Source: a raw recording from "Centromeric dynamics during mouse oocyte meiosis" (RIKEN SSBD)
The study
A collection of confocal time-lapses of mouse oocytes in meiosis, on SUMO, PIAS ligases, Sgo2 and PP2A at centromeres, and on centromeric cohesion.

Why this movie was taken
It is one of several recordings of a two-tag fusion, mEGFP-Rec8f(nc)-mCherry-CENP-C, located at kinetochores. By its name, the Rec8 fragment joining the tags is non-cleavable; other movies in the set use a cleavable version. The pair looks like a test and its control for cutting of Rec8, but the record does not say so. Left: fluorescence, maximum projection of 5 planes 3.9 µm apart; green is mEGFP and magenta mCherry, probably both on the fusion (the archive's colour key seems copied from another set). Right: transmitted light, middle plane only. 192 frames, about 2 min apart, 0 to 381.3 min; 0.138 µm per pixel, field 35 µm. The meiotic stage at the start is not recorded and no treatment is stated. Field jumps are probably re-centring. Images are smoothed, with gamma 0.8 and one fixed contrast per channel, so a weak channel can show mostly background. Bleaching is uncorrected; 2 frames are missing and black. Signals outside the 5 planes are not seen.

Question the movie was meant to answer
How do the green and magenta signals at kinetochores behave, relative to each other and over time, when the linking fragment is the non-cleavable version?

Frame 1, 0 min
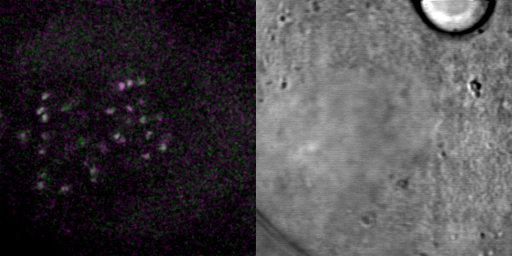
The oocyte is carrying a reporter on its kinetochores, the structures that attach chromosomes to spindle microtubules. The CENP-C part anchors the fusion there, with mCherry beside it and mEGFP at the far end of a Rec8 fragment. In mouse meiosis I, homologous chromosomes are held together as 20 bivalents by Rec8 cohesin. At anaphase I, separase cuts arm Rec8, while Sgo2 and PP2A keep centromeric Rec8 uncut, so sister chromatids stay paired until meiosis II. If separase cuts a cleavable linker, mEGFP should leave while mCherry stays; a non-cleavable linker should keep both in place, which would show whether mEGFP loss has causes other than cutting.

Here the two tags mostly coincide in about 30 small foci, as expected of an intact fusion. Dim foci that favour one tag are too close to noise to count as cleavage. The foci form two sets of about 15 each, a loose column nearer the cell edge and a broader group deeper inside, with centres about 11 µm apart and few foci between. They overlie granule-poor cytoplasm, probably the spindle region, and no nuclear envelope or nucleolus is evident, so the nucleus has probably broken down. Two equal sets with a gap suit early anaphase I better than a single metaphase plate, although one frame cannot exclude an unusually scattered prometaphase I.

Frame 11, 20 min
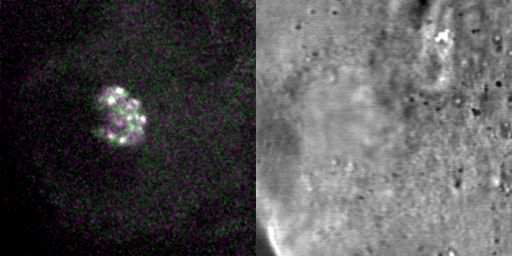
The oocyte is pulling its chromosomes apart, in what is most probably anaphase I. The two kinetochore groups moved from about 11 µm apart to about 26 µm by 6 min and nearly 30 µm by 8–10 min, so most of the separation took 6 min and it was already under way in the first frames. One group reached the cortex, where the polar body would form, though no closed furrow is seen. Re-centring then left only the inner set in view, probably the one the oocyte keeps. By 14 to 20 min its kinetochores have packed into a curved cluster about 8 µm long, as expected when chromosomes gather near a spindle pole.

Separase must have acted on arm Rec8 to permit this, yet mEGFP stays with mCherry on the clustered foci, as expected if the linker resists cutting. In companion oocytes with the cleavable linker, mEGFP falls relative to mCherry by about a fifth to two-fifths around chromosome separation; here the ratio does not fall and even rises slightly. The cortical group looks relatively richer in mEGFP than the inner one for as long as both are seen, which is the same for 0–10 min and not a loss of mEGFP, so depth or position in the field is a likelier cause than cleavage. Both tags look brighter, perhaps because crowded foci overlap in projection and lie better in focus.

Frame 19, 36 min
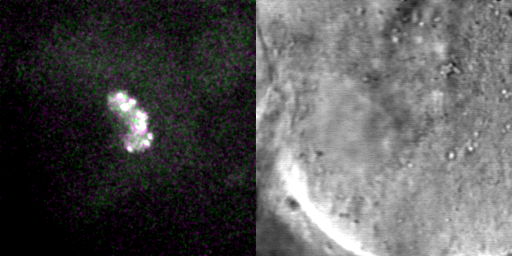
The oocyte is probably moving from late anaphase I toward telophase and first polar body formation. Its cortex has come about 6 µm closer to the retained kinetochores, and by 30 to 36 min granular material lies beyond the cell edge, with folded boundaries beside the spindle region. This suggests a furrow pinching off the polar body, though cell rotation or a change of focus could also draw the edge in, and no closed furrow or second kinetochore set is in view.

The retained kinetochores have gone from an open, curved cluster to a narrow arc by gradual narrowing: the group is about 6 µm wide at 20 min, 5 µm at 28 min and 4 µm from 34 min, while staying 8–9 µm long. The chromosomes may have packed together as the anaphase spindle reorganised, or a curved sheet may have turned edge-on; it need not be a metaphase II plate yet.

mEGFP still sits with mCherry on these foci, and the brief local imbalances do not persist, so the linker shows no progressive loss of mEGFP after anaphase onset. Saturated foci could hide a small loss.

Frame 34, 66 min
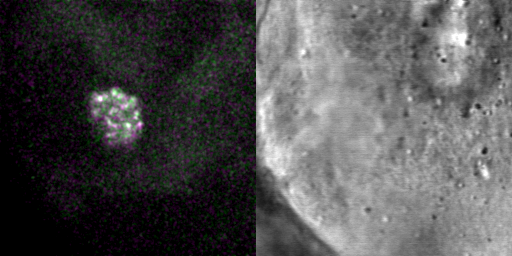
The retained kinetochores have opened from a narrow arc into a rounded group about 6 by 8 µm, with no further poleward movement in view. The widening is gradual, clearest after 56 min, while the length shrinks slightly toward 7.6 µm. A sheet of kinetochores slowly turning its face toward the viewer would do this, favouring the earlier edge-on explanation over tighter packing. Spindle rotation is well described at second polar body extrusion but disputed for the first (PMC6168559), so chromosomes loosening as a meiosis II spindle assembles fits at least as well.

Granule-poor cytoplasm, faintly rimmed on its inner side, still surrounds the group and is probably a spindle zone. From 52 min the cell edge has a small notch, perhaps the furrow margin, but neither a closed polar body nor its kinetochores can be seen.

mEGFP and mCherry have dimmed together, probably because foci overlap less in projection, with bleaching or focus contributing. With less saturation, most foci still carry both tags, so the non-cleavable linker shows no selective mEGFP loss; scattered one-tag-biased foci do not form a trend.

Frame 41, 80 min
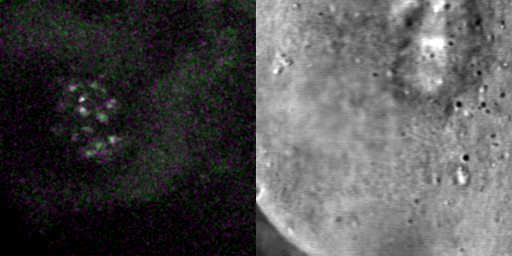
The oocyte's retained chromosomes are dispersing, probably as a meiosis II spindle starts to assemble and its microtubules pull the dyads in different directions (prometaphase II). The kinetochores are still packed at 68 min. By 72 min they have opened into a looser group with several foci around its rim, and by 80 min they span about 9 by 12 µm. A turning sheet could not easily enlarge both dimensions, so chromosome loosening now explains more than the rotation favoured earlier. The gap between two subgroups at 78–80 min is probably uneven spreading: unfertilised mouse oocytes normally arrest at metaphase II, and no plate has formed here. Most of the group's displacement follows the whole cell's drift.

The notch at the cell edge is clearest at 76–78 min, but polar body closure remains unseen.

mEGFP and mCherry fade together, through less overlap, bleaching or foci leaving the imaged planes. mCherry-biased foci at 72–76 min give way to foci carrying both tags, so there is still no lasting selective mEGFP loss.

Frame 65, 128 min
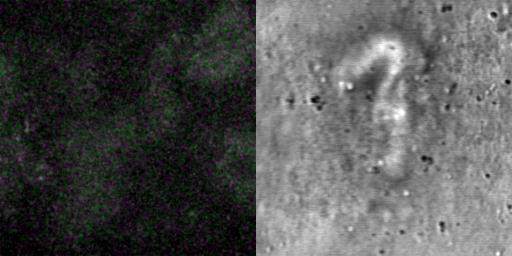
The retained kinetochores keep spreading and show no sign of congressing. The group grows from about 9 by 11 µm to roughly 13 µm across at 96–104 min, and at 120 min its visible part is a loose column about 17 µm long, cut by the field edge. Spindle microtubules are probably pulling the dyads apart in prometaphase II. A metaphase II plate seen face-on could give a broad disc, but not easily this column. In companion oocytes, with either linker, the kinetochores also loosen after anaphase I, mostly to 8–12 µm, so the loosening is probably ordinary, while the long column may be unusual scatter.

The oocyte itself shifts or rotates: its cortex slides out of view by about 120 min and the kinetochores drift the same way. The hooked bright structure that moves fully into view by 128 min is probably the injection oil droplet seen out of focus. It can be followed back to the sharp round droplet of the first frames, and similar droplets lie inside companion oocytes, so it says nothing about a surface fold or the polar body, whose closure is still not shown.

mCherry-biased foci at 104 min and mEGFP-biased foci at 112 min give way to a mixture, so there is no lasting selective mEGFP loss. By 128 min both tags have nearly vanished together, most likely because kinetochores left the field or imaged planes, so this frame cannot test the linker.

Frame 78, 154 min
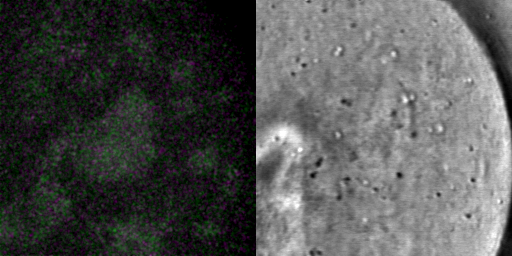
The oocyte is drifting, and it has carried its kinetochores out of view rather than lost the reporter from them. At 132-136 min a few foci, most still carrying both mEGFP and mCherry, remain near the field edge. By 136 min they form a short row about 6 µm long, shifting together with the oil droplet left by microinjection. From 140 min none are seen, and if they kept their place relative to the droplet they would lie well outside the field, which supports the earlier explanation for the 128 min dimming. The row is cut off, so it cannot show whether a metaphase II plate is forming.

The droplet travels with little change of shape and is not part of the cell surface, so it carries no information on constriction or polar body closure. A smooth stretch of cortex comes into view on the other side.

The diffuse patches also move with the cell and show both channels. They continue the hazy cytoplasm that bordered the spindle region earlier and are probably cytoplasmic fusion or autofluorescence in organelle-rich cytoplasm, not kinetochores, so after 136 min these frames cannot test the linker.

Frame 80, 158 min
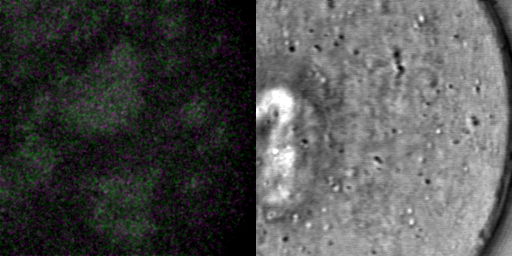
The oocyte keeps drifting as one body, and its kinetochores have not come back into view. The oil droplet travels about 5 µm along the same direction as the diffuse patches, which move about 6 µm, faster after 156 min, while the smooth cortex slides past on the far side. This shared movement points to bulk motion of the cell more than to spindle or chromosome movement.

As the cell shifts, the lower end of the droplet's bright, out-of-focus image comes into view, about 16 µm long with a dark halo around it. It is a bounded inclusion within the cytoplasm, not a fold or the flank of the polar body, so polar body closure remains unshown.

A second diffuse patch enters more fully but contains no focal signal, which fits cytoplasmic fusion or autofluorescence. With no kinetochores in view, the linker and metaphase II alignment still cannot be judged.

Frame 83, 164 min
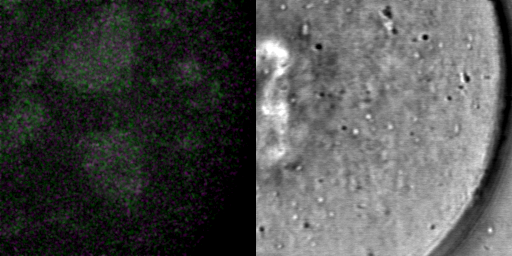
The oocyte still shows no kinetochores in view, and its contents shift together again, this time mostly in a single step. From 158 to 162 min the oil droplet and patches move only about 1 µm; by 164 min the droplet, the diffuse fluorescent patches and a persistent pair of granules have all moved about 5 µm the same way. So abrupt a displacement is more probably re-centring or a jolt of the whole cell than streaming or spindle movement.

The droplet's image keeps its length of about 16 µm, but its upper part looks less arched and its middle narrower. Because nearby granules also change contrast at that step, this is a new focal level of a refractile inclusion, not constriction, and polar body closure remains unshown.

The diffuse patches keep their shapes without forming foci, still fitting cytoplasmic fusion or autofluorescence. Neither mEGFP retention on the non-cleavable linker nor metaphase II alignment can be judged here.

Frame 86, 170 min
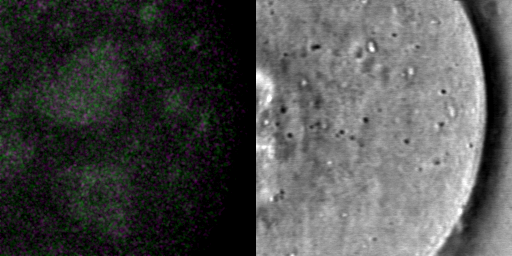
The oocyte again carries its contents as one body, with no kinetochores in view. From 164 to 166 min the oil droplet, the diffuse patches and the cortex shift together by about 3.5 µm, mostly parallel to the nearby cortex. They barely move by 168 min, then shift roughly another 1 µm by 170 min. The two large patches keep their spacing throughout, so a jolt or re-centring of the whole cell explains this better than cytoplasmic streaming.

Different granules sharpen near the cortex after the first step, so the focal level has probably changed too. The droplet now lies partly outside the field; it is an injected inclusion and was never a guide to polar body closure, which remains unseen.

A small diffuse patch enters by 170 min, carrying both channels but no sharp focus. Like the larger patches, it is more likely cytoplasmic fusion or autofluorescence than kinetochores, so mEGFP retention on the non-cleavable linker and metaphase II alignment remain untested.

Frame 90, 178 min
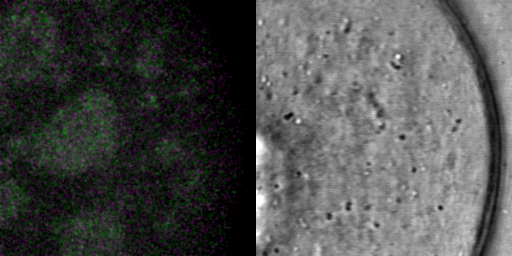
The oocyte is still being displaced as one body, with no recognisable kinetochores in view. The largest diffuse patch moves about 3 µm by 172 min, barely moves by 174 min, then travels roughly another 3 µm by 178 min, nearly parallel to the adjacent cortex. The rounded cell edge shifts by a similar amount, and the oil droplet, now a sliver with a dark halo at the field edge, stays beside the same patch. Drift or re-centring of the whole cell therefore explains this better than cytoplasmic streaming or turning.

Granules between the patches change their arrangement every 2 min while the patches keep theirs. The changing look of the cell edge shows that the focal level shifts too, so most granules are probably passing in and out of the single transmitted plane rather than being rearranged.

Another broad patch enters, and a tiny brighter spot at 178 min is close to noise. Polar body closure, linker integrity and metaphase II alignment remain untested.

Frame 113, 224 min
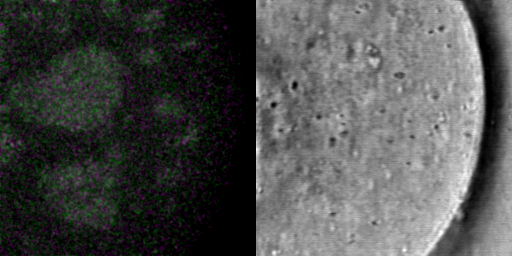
The oocyte's interior is nearly stationary here, and its kinetochores remain out of view. The diffuse fluorescent patches keep their shapes and spacing while moving back and forth together, along the cortex, by about 2–5 µm; only the last step, about 6 µm from 216 to 224 min, leaves a lasting offset. Motion that reverses like this fits re-centring or small jolts of the whole cell better than streaming or steady rotation.

The granules seen at 178 min reappear at 208 min in almost the same arrangement, displaced by about 2 µm along with the patches, when the cell edge also regains its earlier appearance. The microscope has probably returned to a similar focal level, so granules stay close to their neighbours for 30 min and the cytoplasm is not being stirred much at this depth.

Both channels persist in the patches without focal signal, consistent with cytoplasmic fusion or autofluorescence. Linker integrity, polar body closure and metaphase II alignment remain untested.

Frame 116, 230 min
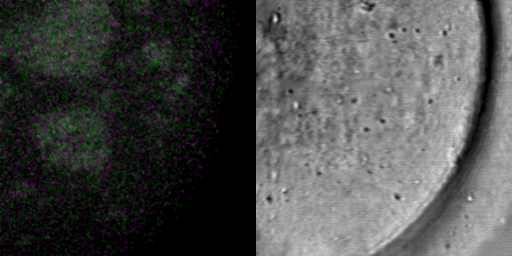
The oocyte is displaced as a whole while its interior stays almost fixed, and no kinetochores return. The diffuse patches first slip back by 1–2 µm at 226 min, then travel about 4–5 µm the opposite way in each of the next two steps, keeping their shapes and spacing. A tiny irregularity on the cortex moves with them, and the cell's rounded outline shifts by a similar amount. Streaming should have carried cytoplasm past the cortex, and rotation should have left a round outline roughly in place, so translation or re-centring of the whole cell explains this best.

The cortical irregularity neither deepens nor spreads. It is probably a small surface bump or adhering material rather than a furrow, and cannot be matched to the notch seen after 52 min. Some granules change contrast, probably with focus.

The patches still carry both channels without foci, so they do not test linker integrity; polar body closure and metaphase II alignment also remain untested.

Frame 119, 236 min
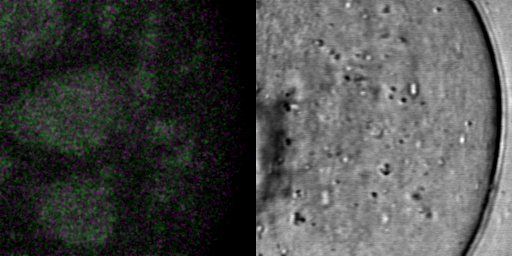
The oocyte is again carried along as one unit, with no kinetochores in view. The diffuse fluorescent patches travel about 7 µm by 234 min and 3 µm more by 236 min, mostly parallel to the cortex and at a roughly even pace, keeping their spacing. The rounded cell edge travels in the same direction, so whole-cell drift or re-centring still explains this better than streaming.

The cortical irregularity follows to 234 min, but by 236 min it is gone from its expected place. The cell edge sharpens and different granules appear at that step, so focus probably shifted; the bump is a local feature at one depth and gives no sign of an advancing furrow. A dark, blurred zone with granules at its margin also becomes clear deeper inside. It lies where the dark halo of the injected oil droplet was seen earlier, beside the main patch, so it is probably that halo rather than clustered organelles, and carries no focal signal marking it as a spindle.

Newly entered patches show both channels diffusely, so linker integrity, polar body closure and metaphase II alignment remain untested.

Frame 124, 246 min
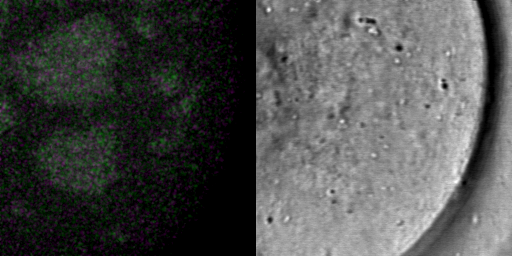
The oocyte is still being displaced as a unit, and the motion is slowing. The two large diffuse patches and the smaller group nearer the cortex move about 7-8 µm together, mostly before 242 min, with only about 1 µm in each of the last two steps. All keep their arrangement, and the rounded cell outline shifts the same way, so whole-cell drift or re-centring still explains this better than streaming or rotation.

The cell edge broadens from a thin rim to a wide dark band, while the dark inner zone noted at 236 min fades. This probably means the focal plane now meets the cortex obliquely rather than that the cortex changed; the inner zone, probably the oil droplet's halo, fades because it is seen only at some focal levels. A cortical spot, clearest from 242 min, travels with the patches without deepening into a furrow.

No focal kinetochore signal returns, so linker integrity, metaphase II alignment and polar body closure remain untested.

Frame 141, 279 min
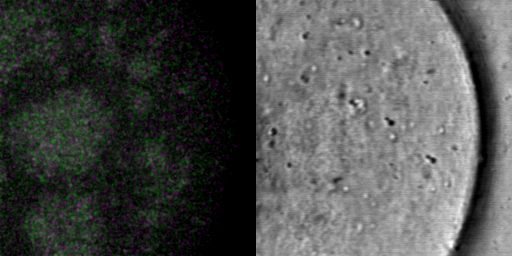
The oocyte's cytoplasm is stable over these 33 min while the whole cell is carried along, and no kinetochores return. The two large diffuse patches shift about 9 µm, roughly parallel to the nearby cortex. They move some 3–4 µm by 252 min, show little net movement until 268 min, then go further, fastest after 273 min. A dark granule with its bright companion and a nearby double granule travel with them, changing their spacing by less than about 1 µm. This strengthens the case against streaming: granules are only jostled locally. The rounded outline and the cortical spot follow too, so translation or re-centring explains this better than rotation, and the spot still does not deepen into a furrow.

The bright, broad cell edge and missing granules at 273 min are a focus excursion, since both revert by 279 min.

The patches still carry both tags' channels without foci, so their persistence says nothing about linker integrity; metaphase II alignment and polar body closure remain untested.

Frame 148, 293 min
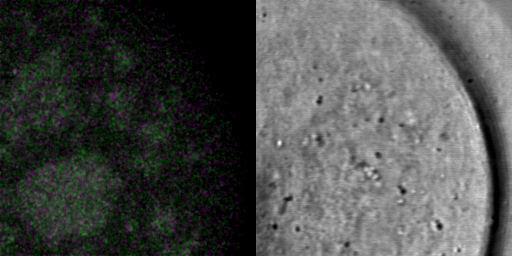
The oocyte's interior stays coherent while the whole cell is carried along in fits and starts, and no kinetochores return. The main diffuse patch slips back about 3 µm by 283 min, recovers by 287 min, then advances in two larger steps of 4–6 µm with a small reversal between them, for a net shift of about 8–9 µm, roughly parallel to the nearby cortex. The bright granule cluster, a dark granule with its bright companion and a double granule take the same net path and keep their spacing to about 1 µm. The cortical irregularity follows without deepening, so repeated re-centring or small jolts explain this better than streaming or rotation.

Most of the granules vanish and reappear as the cell edge changes look, reflecting focus rather than reorganisation.

The main patch is rounded and 10–12 µm across, yet no nuclear envelope or nucleolus is visible there in the single transmitted plane. Cytoplasmic fusion or autofluorescence in an organelle-rich region remains likelier than a nucleus. Linker integrity, metaphase II alignment and polar body closure remain untested.

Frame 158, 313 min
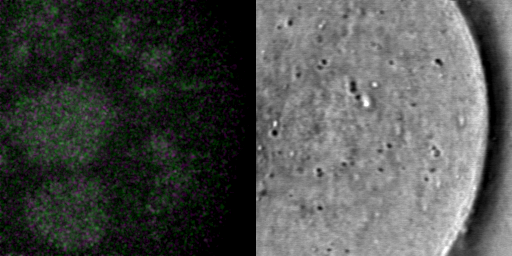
The oocyte is displaced as a whole again, with its interior intact, and no kinetochores return. The main diffuse patch and the granule cluster beside it travel about 10 µm together, roughly parallel to the cortex, and keep their spacing to within about 1 µm. They advance by 299 min, slip back 1–2 µm by 303 min, advance, slip back again by 309 min, then make their largest step, about 5–6 µm, by 313 min. At both reversals the cell edge turns thinner and darker, so focus shifted along with position. That coupling favours stage re-centring or jolts over streaming.

The displacement brings in a second rounded patch about 11 µm across, with both channels diffuse and no foci. Neither patch has a resolved nuclear envelope or nucleolus, so organelle-rich regions holding fusion or autofluorescence remain likelier than nuclei, though the single transmitted plane could miss these features.

Retention of mEGFP on the non-cleavable linker, metaphase II alignment and polar body closure remain untested.

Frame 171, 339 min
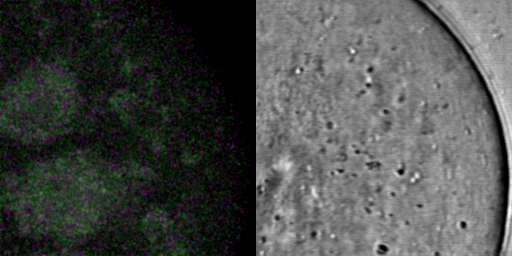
The oocyte is still displaced as a whole with its interior intact, and no kinetochores return. The two rounded diffuse patches slip back about 3 µm by 317 min and recover by 321 min. At 323 min they and the granules jump back together by nearly 5 µm, then return about 3–4 µm by 327 min, and they step another 3 µm by 335 min. So brief a jolt, shared by patches and granules, is a whole-cell shift.

At 339 min the optical level and position change together: the cortex becomes a thin dark line, the outline moves, and a different granule field appears with a blurred bright streak deep inside. The main patch has moved only about 4–5 µm further and is now the lower, broader one, while a smaller patch has come in above it, so the new arrangement is not cytoplasmic reorganisation. The streak is probably out-of-focus organelles, and no foci mark it as a spindle.

mEGFP retention on the linker, metaphase II alignment and polar body closure remain untested.

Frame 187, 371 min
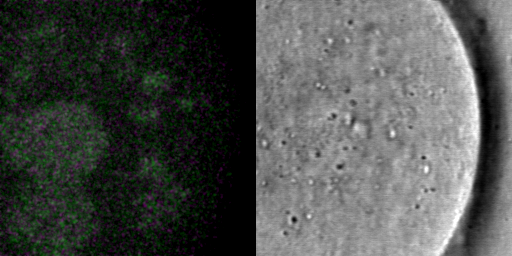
The oocyte rocks back and forth as one body with its interior intact, and no kinetochores return. The main diffuse patch moves about 7 µm by 345 min, back by 349 min and out again by 355 min. It then reverses by about 6 µm at 365 min and recovers most of that by 371 min. A dark granule cluster holds its place beside the patch at 345 and 355 min and follows it at 365 min, so stage or re-centring shifts explain this better than streaming.

Three patches in a row are now visible together, the main one in the middle, which confirms that earlier changes in the visible pair came from the field moving over a fixed arrangement.

The rounder outline with a broad, bright-rimmed edge at 371 min probably marks a shifted focal plane, not cell shrinkage or furrowing. Smaller patches near the cortex are too diffuse for kinetochores and keep pace with the larger ones, so mEGFP retention on the linker, metaphase II alignment and polar body closure remain untested.

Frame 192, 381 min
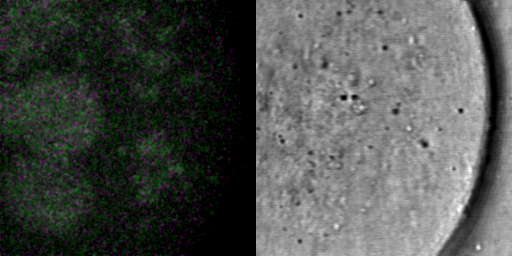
The oocyte ends the recording with its interior intact, still displaced as one body and with no kinetochores in view. The diffuse patches move about 6 µm parallel to the cortex by 373 min and 2 µm more by 375 min, then drift back for a net shift of about 3 µm. A central granule cluster and a small cortical bump follow them, as whole-cell displacement predicts, and the bump does not deepen into a furrow.

The cluster changes between bright and dark, and most granules vanish at 377 min but return by 379 min. These are probably refractile organelles or lipid droplets crossing focus, not being rearranged.

The movie therefore answers its question only until about 136 min. mEGFP stayed with mCherry on most visible kinetochores through and after anaphase I, with a ratio that never dipped. In companion oocytes with the cleavable linker, mEGFP falls by about a fifth to two-fifths relative to mCherry around anaphase and recovers over roughly an hour, so the steady ratio here is what an uncut linker should give. Later linker integrity, metaphase II alignment and polar body closure remain unknown.

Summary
The oocyte's kinetochores carry a fusion anchored by CENP-C, with mCherry and mEGFP joined through a non-cleavable Rec8 fragment. In meiosis I, separase cuts cohesin on chromosome arms so that homologues can part, while protected centromeric cohesin keeps sister chromatids paired. At 0 min the two kinetochore groups were already separating, most probably in early anaphase I; their distance grew from about 11 to 26 µm by 6 min and nearly 30 µm by 10 min. One group reached the cortex and left view. The retained group clustered by 14–20 min, narrowed gradually to an arc 4 µm wide by 34 min, and rounded out mainly after 56 min, perhaps by turning. From 72 min it loosened, reaching about 13 µm across at 96–104 min and a 17 µm column at 120 min, probably as a meiosis II spindle pulled on the dyads. No metaphase II plate or closed polar body was seen. The bright hooked structure that later crosses the field is probably the injection oil droplet out of focus, not a cell boundary. After 136 min no kinetochores were recognisable; the rest shows mainly whole-cell displacement, focus shifts and stable cytoplasm.

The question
The movie answers it partly. mEGFP and mCherry coincided on most kinetochores at 0 min and stayed together through anaphase separation (0–10 min), clustering (14–20 min) and dispersal (72–120 min), with a few two-tag foci still visible at 132–136 min. Their signals rose and fell together: the mEGFP to mCherry ratio rose slightly over the first 20 min and then stayed flat, with no lasting dip. In three companion oocytes with the cleavable linker the same ratio fell by about a fifth to two-fifths around anaphase I and recovered over roughly an hour, while two other non-cleavable oocytes showed no such fall. This fits a linker that resists separase, as colour-change separase sensors would predict (PMC12436617), although cleavage itself was not assayed. Saturation from about 18 to 60 min could hide small losses, and this oocyte has no pre-anaphase baseline. The joint dimming by 128 min reflects kinetochores leaving the imaged volume, so later frames, including 178, 279 and 381 min, cannot test the linker.

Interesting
1. The retained kinetochores kept spreading from 72 to 120 min without congressing. Companion oocytes with either linker also loosened after anaphase I, mostly to 8–12 µm, so the non-cleavable fusion is unlikely to be the sole cause; the 17 µm column is wider than theirs and could be a delayed or disturbed spindle. The spreading is fairly certain, its cause is not. Wider-field imaging with labelled tubulin and DNA, comparing cleavable, non-cleavable and uninjected oocytes, would test this.

2. The kinetochore group went from a curved cluster to a narrow arc and back to a rounded group between 20 and 66 min. A sheet turning with the spindle could explain this, as could compaction then loosening; rotation during first polar body extrusion is disputed (PMC6168559). I have low confidence in turning. Full-depth 3D tracking of kinetochores and spindle poles would separate them.

3. Diffuse patches about 10–12 µm across persisted for hours in both channels, keeping their spacing. They continue the hazy cytoplasm that bordered the spindle earlier, where mouse oocytes are known to concentrate ER-like vesicles and mitochondria (PMC6959240), so they may be organelle-rich regions with autofluorescence or trapped fusion. Their persistence is clear, their identity uncertain. Uninjected oocytes, spectral imaging, and mitochondrial and ER markers would help identify them.

